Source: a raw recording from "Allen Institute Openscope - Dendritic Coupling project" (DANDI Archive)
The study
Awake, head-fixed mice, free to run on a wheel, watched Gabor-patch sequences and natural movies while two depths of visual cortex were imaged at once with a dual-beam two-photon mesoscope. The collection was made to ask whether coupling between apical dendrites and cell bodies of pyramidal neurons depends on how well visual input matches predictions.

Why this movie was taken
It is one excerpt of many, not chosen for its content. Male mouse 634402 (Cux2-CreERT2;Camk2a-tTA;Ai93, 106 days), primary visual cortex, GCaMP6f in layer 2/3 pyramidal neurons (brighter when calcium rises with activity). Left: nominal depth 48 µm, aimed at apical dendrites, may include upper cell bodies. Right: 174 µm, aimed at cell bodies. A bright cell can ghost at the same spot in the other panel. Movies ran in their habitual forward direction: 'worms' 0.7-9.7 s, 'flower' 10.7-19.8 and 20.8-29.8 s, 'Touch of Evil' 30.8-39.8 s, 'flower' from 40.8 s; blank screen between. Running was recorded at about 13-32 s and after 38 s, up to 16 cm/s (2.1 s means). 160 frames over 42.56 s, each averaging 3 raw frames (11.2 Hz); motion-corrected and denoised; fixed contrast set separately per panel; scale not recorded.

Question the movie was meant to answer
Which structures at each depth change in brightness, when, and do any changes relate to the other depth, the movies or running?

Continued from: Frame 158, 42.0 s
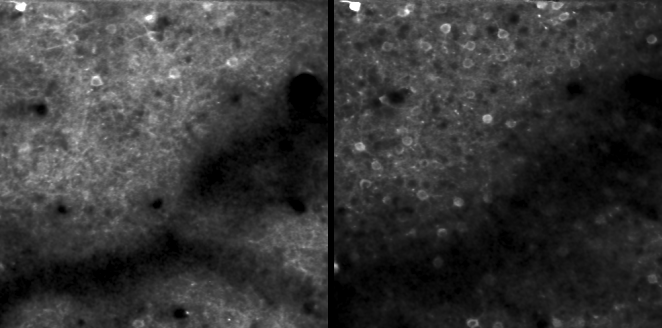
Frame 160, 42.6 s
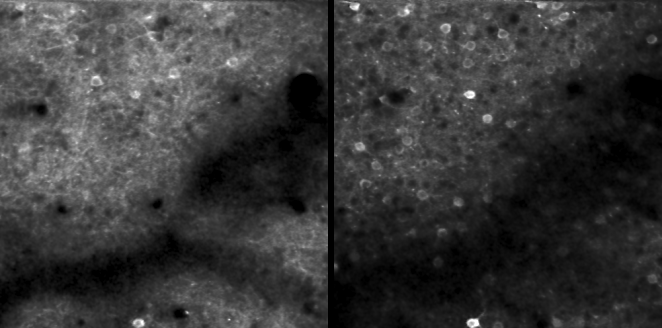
Two deep neurons that fired a few seconds ago fire again as the earlier edge cell loses calcium, so activity about two seconds into 'flower' returns partly to the same cells. One, the edge neuron across the vessel that was intense at 39.3 s, is already raised at 42.0 s and intense by 42.3–42.6 s, with the same proximal dendrite lit, probably because a spike burst invades it. The second, the central soma of 38.5 s, is still a nucleus-sparing ring at 42.3 s and intense at 42.6 s, so the two are staggered by a few tenths of a second. Both have round shallow matches that brighten in step, probably ghosts.

The upper structure beside the vessel weakens by 42.6 s without calcium spreading into its processes as it did at 22.2 s. This weakens the hint of repeated visual drive, although the same movie phase can evoke variable responses. The diffuse felt climbs back by about 3% at both depths from its dip after onset, a much smaller rebound than at 22.2 s despite similar running.

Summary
Layer 2/3 pyramidal neurons signal through brief calcium rises: spikes fill the soma, can invade proximal dendrites, and may reach tufts that also receive local and feedback input. Here strong activity was sparse and passed from cell to cell, over a weak fluctuation shared by the diffuse felt of processes at both depths. A long shallow neurite was already losing calcium at 0.0–0.5 s, before any movie. Two shallow arbors and a deep soma lit at 2.4–2.9 s in 'worms', and the same cells lit in nearly the same order at 12.3–13.4 s in the first 'flower'. At 22.2 s in the second, that soma fired again with the shadow-margin soma and an upper cell, while the arbors stayed dark. Events thinned during 'Touch of Evil' (about 32–37 s), then resumed at 38.5–39.3 s and as 'flower' returned. Somatic rings typically reappeared within a few seconds as calcium cleared.

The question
Largely for timing, only partly for coupling. A shared response does follow movie onset: the felt dims by roughly 5–10% at both depths about 0.5–1.2 s after all five onsets, then recovers, most strongly near 22.2 s. Neuropil in this cortex is known to respond to visual input more reliably than somata and coherently over 200 µm [PMC5519560]; blood flow could contribute here. One deep edge soma fired 0.5–1.1 s after all five onsets and a second after three. Running is not required, since the clusters and dips also came during still 'worms', and neither depth simply follows it. Round shallow flashes over deep somata are about a third as strong and in step, so they are probably ghosts. The best candidate link is an irregular deep structure and a displaced shallow segment that lit together at 4.8 and 14.7 s; the others, at 5.9–6.4 and 23.6–24.1 s, have no traceable connection either.

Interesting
First, activity in the first 9 s presentation matches the second at zero delay (pattern correlation about 0.5 at each depth, higher than at any other shift), although they are listed as 'worms' and 'flower', whereas the two full 'flower' passes match poorly. Timing from onset, similar movie features or a labelling error could explain it; checking the stimulus log and more repeats would decide. I am confident of the match, not of its cause. In other recordings, responses to a repeated movie keep their times but vary in gain [PMC8397750].

Second, the deep edge neuron across the vessel was intense at 24.1 s in 'flower', at 39.3 s in 'Touch of Evil' and at 42.6 s in 'flower'. It does not respond to one movie alone; all three came with running recorded, so arousal may matter. I am sure of its identity, as the same dendrite lights each time, but not of its drive.

Third, the upper cell beside the vessel lit at 3.5, 15.8, 21.9 and 41.5 s but filled its processes only from 22.2 s, its strongest event. Calcium spread may vary with spike number or dendritic excitability. I am moderately sure of the difference, though weak branch signals could be missed; faster volumetric imaging with somatic recording could test the mechanism.

